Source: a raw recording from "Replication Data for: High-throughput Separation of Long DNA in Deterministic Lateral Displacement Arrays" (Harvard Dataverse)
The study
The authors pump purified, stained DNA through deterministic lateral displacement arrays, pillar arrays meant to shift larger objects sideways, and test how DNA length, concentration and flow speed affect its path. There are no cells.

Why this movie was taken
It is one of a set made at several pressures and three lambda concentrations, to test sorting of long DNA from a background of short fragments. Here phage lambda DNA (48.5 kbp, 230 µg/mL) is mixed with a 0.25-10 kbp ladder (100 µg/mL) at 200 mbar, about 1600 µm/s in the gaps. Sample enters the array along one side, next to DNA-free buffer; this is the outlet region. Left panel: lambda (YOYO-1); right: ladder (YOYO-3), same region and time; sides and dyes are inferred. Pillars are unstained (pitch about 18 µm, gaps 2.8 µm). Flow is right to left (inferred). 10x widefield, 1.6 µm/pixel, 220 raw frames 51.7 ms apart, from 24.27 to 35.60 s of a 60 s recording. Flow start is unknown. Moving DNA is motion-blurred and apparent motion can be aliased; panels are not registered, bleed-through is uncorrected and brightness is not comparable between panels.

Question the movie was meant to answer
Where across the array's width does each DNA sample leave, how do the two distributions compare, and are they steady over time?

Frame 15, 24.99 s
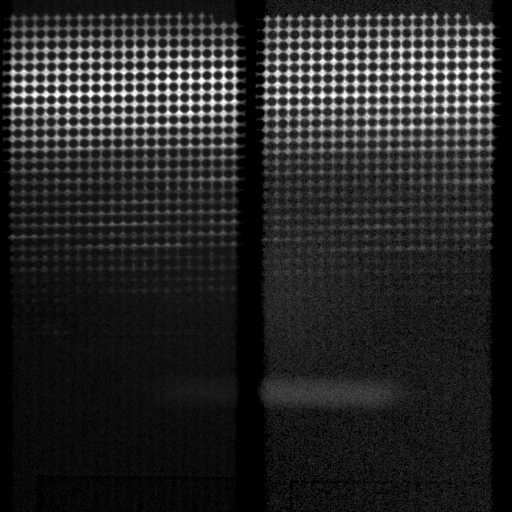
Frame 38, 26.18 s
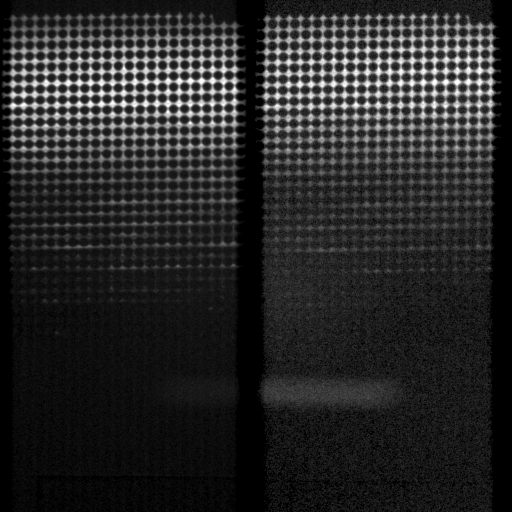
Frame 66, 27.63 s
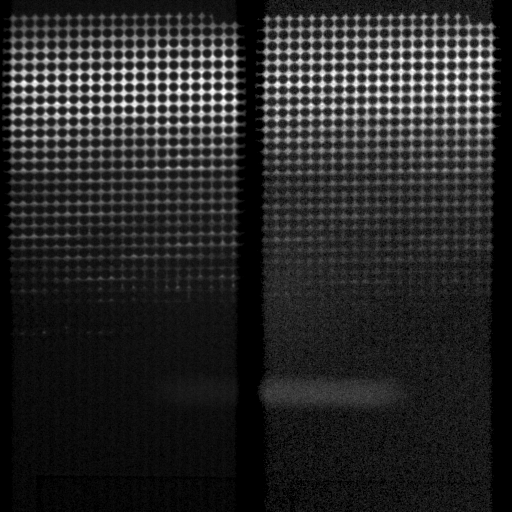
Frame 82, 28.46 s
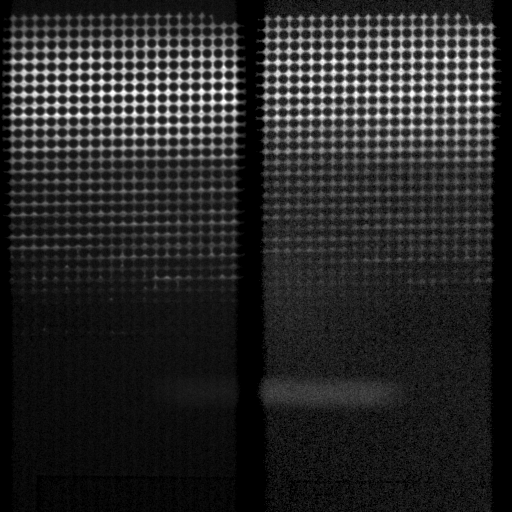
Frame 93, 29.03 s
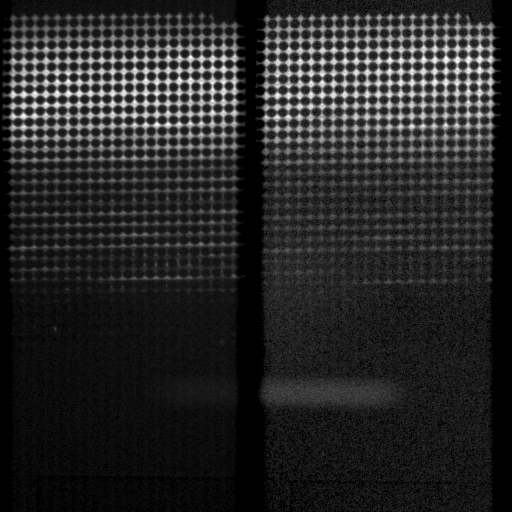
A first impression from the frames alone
Fringe 'parcels' may be one continuous lambda filament whose lateral position flaps upstream. Several frames show complementary segments in adjacent rows: one row carries lambda downstream while the neighbouring row carries it upstream, with the tail of one near the head of the next (24.89-25.20 s, 32.08-32.55 s, 33.63-33.74 s, 34.62 s). The notes read these as separate pulses with uneven supply. The same pictures fit a nearly constant thin streak of lambda whose upstream position wanders by about one row, so each row sees an on/off signal while the neighbours together carry a steady supply. That would turn 'irregular supply' into 'irregular steering', pointing to elastic or viscosity-driven deflection of the flow and not to clumpy DNA.

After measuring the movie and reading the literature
No sign that DNA swaps between neighbouring rows
Long DNA at the edge of the stream arrives in bursts that travel along single pillar rows, and none of the 9 neighbouring row pairs measured alternates more than chance would give, so a strong, lasting thread of DNA flipping between rows is not seen, though a weak or brief one could be missed.

Limits first: switching upstream of this view could not be tested, and a weak or brief filament would be missed. In controls, one hopping between two rows throughout was always found at two row-sd, but in 36% of trials at that strength when present for 30% of the movie.

Concentrated lambda DNA leaves this pillar array as a bright core with a dim fringe of separate rows. The first reader saw frames in which one row is lit downstream while its neighbour is lit upstream, and proposed one steady streak flipping between rows.

The segments are real. They travel right to left at about 950 um/s in 10 of 13 rows, and reappear in their own row about six frames later (r 0.34-0.85), with little in the next row.

Alternation is not above chance. In the upstream strip, 0 of 9 neighbouring pairs are significantly anticorrelated and opposite switches match the null (24 against 23.1, p=0.48). Averaged over velocity-aligned rows, fast correlation is -0.001 (null sd 0.033) and slow correlation is +0.18 (0.045). Sums of two to four rows vary 1.00-1.45 times as much as independent rows, where a steady filament needs less than 1. Of the four quoted groups of frames, only 13-19 is strongly complementary (r to -0.73), and such windows occur in 5.3% of cases against 5.7% after shuffling.

Some measurements lean the other way. Velocity-aligned signals gave 40 opposite switches against 29.4+/-5.6, an excess not repeated in the upstream strip. If 3% of the light spilled between rows, fast correlation would become -0.066, about two null sd. Light above the array bounds static spill at 0.3%, but dynamic bounds are looser.

Three other movies agree on fast scales: 0 of 23 pairs significantly negative, 5 positive. On the 20-frame scale one dilute pair is negative.

Over seconds about ten fringe rows brighten together from frame 43 to about 110. This opposes the six innermost rows (r=-0.49, null sd 0.23) but not the whole inner stream (-0.08), so sway and changing supply cannot be told apart from one or two cycles.

The nearest paper is the source itself, PMC9611613, which reports pulsing and lateral wander for concentrated T4 DNA and suggests entanglement and viscoelasticity. PMC10893274 and PMC10603618 describe DNA waves in pillar arrays. Only the row-level negative test is added here. I conclude that the alternating rows are most likely chance pairings. What makes the bursts, uneven supply or steering further upstream, is untested.

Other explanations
1. Steady one-row flapping filament (first reader): about 5% as the main cause. For: frames 13-19 and the 1.9 sd switch excess. Against: it fails both of the first reader's tests. A filament of 1 row-sd, or one of 2 sd present 30% of the time, would usually be missed, so brief or weak flapping is not excluded.

2. Slow sway of the stream edge over many rows: about 20% as a contributor to the slow part. For: fringe rows rise together at frame ~43 and fall by ~100-110; sd of their sum is 19.2 against 10.8 if independent; r=-0.49 (null sd 0.23) with the innermost six rows. Against: r=-0.02 with rows 6-12 and -0.08 with all 16 inner rows; one or two cycles only; core saturation (0.14% of pixels) slightly blunts this test.

3. Slow change in supply to the fringe: about as plausible as rival 2 and not separable from it here.

4. Lamp flicker: unlikely; dark-area sd 0.07 on 2.55, and core and fringe are uncorrelated (r=0.002).

5. Optical spill hiding anticorrelation: unlikely from the static bound, but the dynamic bounds are loose.

6. Aliasing or motion blur: a consistent own-row lag over 184 px argues against it.

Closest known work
Nearest: PMC9611613 (opened): pulsing and lateral wander of concentrated T4 streams in the same device; other DNA, and no row-level statistics in the passages read. PMC10893274 (passages opened): DNA waves in quadratic arrays of 400 ug/mL lambda, C/C* about 4; here the sample is a side stream and no regular wave was resolved. PMC10603618 (passages opened): waves mix two parallel DNA streams; it says earlier DLD work found waves whose local flow direction differs from the bulk, the nearest published 'irregular steering'. PMC5430809 (search abstract only): elastic turbulence in semidilute DNA in a rheometer. Left as new: only the row-by-row negative test, a small technical result.

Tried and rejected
Correlations at high-pass 3, 8, 20 and 40 frames, upstream-only and whole-field; lagged neighbour correlations (-0.07 to 0.11 over all lags and offsets, no negative zero-lag dip); derivative correlation (+0.009); unmixing at 0.03-0.1: fast r becomes -0.066, -0.131 and -0.217 at 0.03, 0.06 and 0.1, so the result depends on spill being below about 3%. The event-triggered spill estimate in a check (0.04-0.64 one row away in most cases) goes against small spill if read optically; it was set aside because DNA truly present in both rows gives the same signal. The dilute fringe chosen automatically in a check lay outside the stream and was redone. The ladder panel gives the same pattern (r 0.01 at high-pass 8, 0.18 at 40, upstream strip) but bleed-through is uncorrected.

Processing: 0.5 px smoothing and fixed contrast cannot link rows 11 px apart; fringe saturation is 0. Averaging over 60 px blurs segments under ~2 frames. Choosing still frames for the first reader could have produced the impression of alternation. The 11 s excerpt limits all slow-scale claims.

